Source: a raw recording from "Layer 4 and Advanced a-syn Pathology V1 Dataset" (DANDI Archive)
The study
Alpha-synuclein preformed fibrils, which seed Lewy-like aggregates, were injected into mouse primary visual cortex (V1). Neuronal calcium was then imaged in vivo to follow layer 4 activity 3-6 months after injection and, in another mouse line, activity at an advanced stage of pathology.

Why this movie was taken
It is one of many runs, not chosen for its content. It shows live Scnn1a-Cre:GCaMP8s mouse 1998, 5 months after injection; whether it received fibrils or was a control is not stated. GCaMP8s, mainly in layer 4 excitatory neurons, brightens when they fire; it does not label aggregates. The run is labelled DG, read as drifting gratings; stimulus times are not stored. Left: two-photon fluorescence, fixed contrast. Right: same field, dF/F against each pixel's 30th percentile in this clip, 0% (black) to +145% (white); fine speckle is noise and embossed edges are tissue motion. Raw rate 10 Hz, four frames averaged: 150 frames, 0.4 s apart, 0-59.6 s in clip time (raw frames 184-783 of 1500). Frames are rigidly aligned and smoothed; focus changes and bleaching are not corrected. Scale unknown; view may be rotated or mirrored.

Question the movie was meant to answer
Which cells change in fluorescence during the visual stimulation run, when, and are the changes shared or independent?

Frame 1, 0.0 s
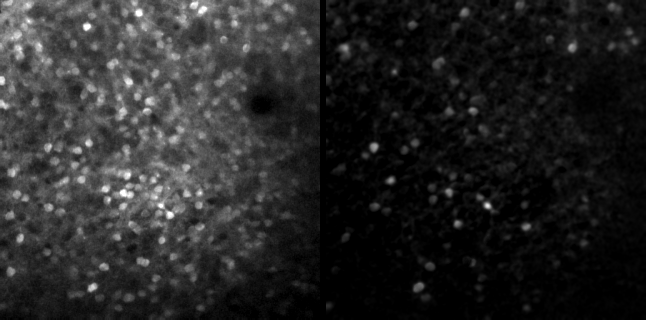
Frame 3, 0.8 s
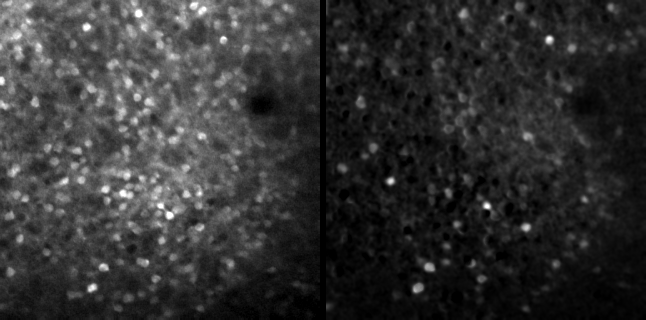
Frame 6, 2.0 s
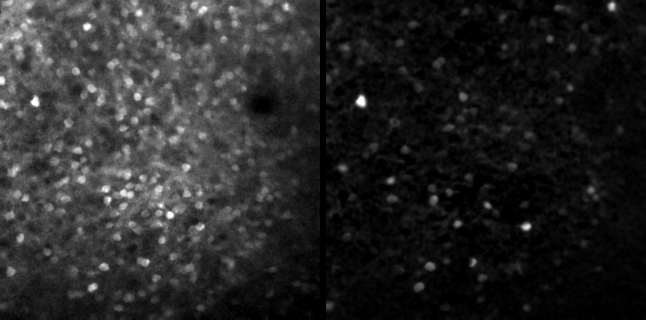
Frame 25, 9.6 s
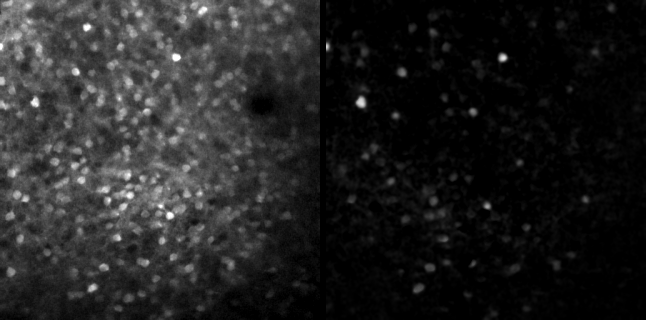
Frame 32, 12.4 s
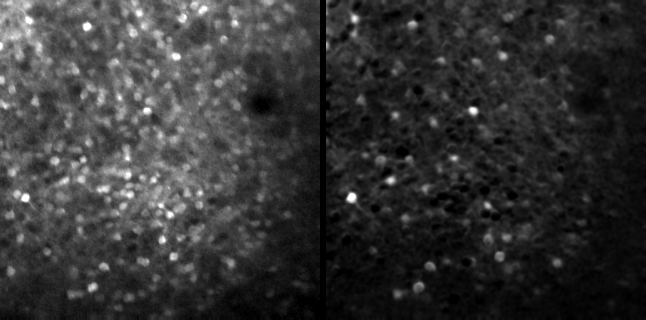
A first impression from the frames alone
Population lulls fall near a grid of about 3.9 s, suggesting a hidden trial clock. Seen: the notes' lulls at 3.6, 7.2, 11.2, 19.2, 23.2, 27.6, 31.2, 34.4, 39.2, 50.8, 54.8 and 58.4 s lie within about 0.5 s of a grid spaced about 3.9 s, which would also have slots near 15.3, 42.8 and 46.7 s. At 15.2 s motion obscures the slot. The drop at 44.0 s is about 1 s late, and the 48.4 s floor is off the grid. The central neuron is up in sampled frames at 0.0, 4.8, 8.4, 12.4 and 16.8 s and weaker between several of them. Inference: a repeated stimulus-and-gap cycle could pace the population while different cells respond on each cycle, which would explain shared lulls with changing membership. Counter-evidence: the summary reports no significant regular period in the neuropil, and I found this grid after the fact in lulls picked by eye, so it may be chance or a slow intrinsic or arousal rhythm.

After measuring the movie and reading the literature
A hidden four-second beat shared by six recordings
Neurons in the mouse visual cortex rise and fall on a shared beat of about four seconds in all six recordings checked; gratings shown on a fixed timetable are the likely cause, but stimulus times were not saved, so the cause is untested.

What cannot be tested comes first: no stimulus times, stimulus-free run, pupil or locomotion record was available, so the cause of the rhythm is inferred.

Layer 4 receives the main thalamic input to visual cortex, so gratings on a fixed timetable should make its cells rise and fall on that timetable, with membership changing as the grating changes. The first reader suspected this from lulls picked by eye. I tested it in 370 cell bodies with local neuropil subtracted, without using the lulls.

The beat is there. In 6 of 6 runs, from four mice, the best single-cell line between 2.6 and 5.7 s lies at 3.94-4.02 s. When the period was fixed from the other five movies, every run passed a time-jitter test (p 0.001-0.015). With no period assumed, 5 of 6 passed; mouse 1101 did not (p 0.20). In the main movie about 21% of cells are strongly locked. From 8 to 74 cells respond per cycle, and none of 370 responds in all 14.

Several results are weaker. The population mean of the main movie gives global p = 0.095 and its neuropil mean shows nothing. All fourteen lulls do not beat chance. Onset timing shows the beat in only 3 of 6 runs, all from one mouse. The first jitter test exceeded its null 95% in 5 of 6, but every surrogate in only one. Circularly shifting cells does not abolish the comb, as each cell keeps its own period.

Could processing have made it? Four-frame averaging makes 4.0 s exactly ten movie frames. Yet no frames repeat, the phase against clip frame differs between movies, and cells in one run lock at opposite phases. Excerpting 60 s limits period precision. Image quality cycles in mouse 1998 and sideways shift in mouse 1152, and dim pixels share the line in some runs, so movement, out-of-focus signal or screen light may contribute. The cell line survives regression of quality, shift and neuropil in all six.

The central neuron pulses near 0.8, 4.8, 8.4 and 12.4 s, then falls silent; the cell bright at 16.8 s is a neighbour.

A grating cycle of about 3.98 s is the best explanation (about 90%). Stimulus phase and direction order were not recovered. Grating-locked layer 4 responses are known; the nearest paper opened, PMC6971207, differs in timing and method. Only this dataset's cycle length is new, and nothing here concerns alpha-synuclein.

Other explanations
1. Chance from lulls picked by eye: possible for the lull list alone (14 lulls p 0.09-0.22); not for unselected cells at a period fixed from other movies (6 of 6, p <= 0.015). <1%.

2. Intrinsic or arousal rhythm: would have to share a period to about 0.04 s either way in four mice. Opposite-phase cells in one run also speak against a single common-mode swing. Pupil and running absent, so not directly excluded. About 4%.

3. Trial-locked movement or focus: image quality has a 4.0 s line in all three runs of mouse 1998 (14.7x, 12.0x, 8.0x median) and shift x does at 3.9 s in mouse 1152 (12.0x), which counts for this rival. Mice 1101 and 1160 show neither, and in all six the cell line survives quality, shift and neuropil regression (3.92-4.08 s). About 4% as sole cause; a companion effect is plausible and would itself be stimulus-locked.

4. Brightness shared by the field: the dimmest 5% of pixels also carry the line in some runs (contrast 9.4 in 1152, 3.5, 2.5 and 2.1 in three, 1.6 in main, 0.9 in rec_16239385; correlation with field mean 0.89-0.96). This may be out-of-focus neuropil, and stimulus-screen light leak cannot be excluded for the common part. It cannot make 21% of cells lock selectively or give opposite phases.

5. Codec or frame averaging (4.0 s = 10 movie frames): see full report. About 1%.

6. Fibril effect: not testable; injection group unknown.

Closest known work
Nearest: PMC6971207 (opened, passages): calcium imaging of layer 4 Scnn1a-Cre cells, eight drifting-grating directions, pseudo-random, 3 s on and 5 s gray. Same cell type and stimulus class. Differs: 8 s cycle, known times, one-photon endoscope, no fibrils.

PMC8397766 (opened, passages): two-photon V1, 12 directions in order, 2 s on and 4 s gray, cells selective for one or two orientations. Differs: 6 s cycle.

PMC7092962 (opened, passages): nearly all layer 4 cells respond to gratings; 6.5 s on and 13 s blank.

PMC8643497 (opened, passages): in vivo cortex after striatal fibrils; the visual/grating/stimulus search returned only references.

Left as new: only the about 3.98 s cycle of these six unlabelled runs.

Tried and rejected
- Field matching between runs of mouse 1998: no overlap (r 0.09, -0.09).
- Cross-movie slot-similarity for a shared direction order: inconsistent, best offsets mostly not at raw alignment.
- Phase from raw frame 0: 0.01, 0.17, 0.35 s in three movies; 1.22, 1.80, 2.77 s in three.
- Onset-rate test: no peak near 4 s in mice 1101, 1152 and 1160.
- First jitter test: peak was searched only within 3.4-4.6 s; line above null 95% in 5 of 6, above every surrogate in 1 of 6 (main). Replaced by the wide and fixed-period tests of a check.
- Comb after regression in rec_16239388: hardly above another period (0.026 against 0.025).
- Independent circular shifts of cells: the shifted comb at 4 s exceeded the observed one in 40/40 draws in 5 of 6 movies and 0/40 in rec_16239385. I reject this as a null because each cell keeps its 4 s period and random phases escape the common-mean subtraction (inference); it means the comb does not show that cells are synchronised.
- Later raw frames of the main run: unavailable.

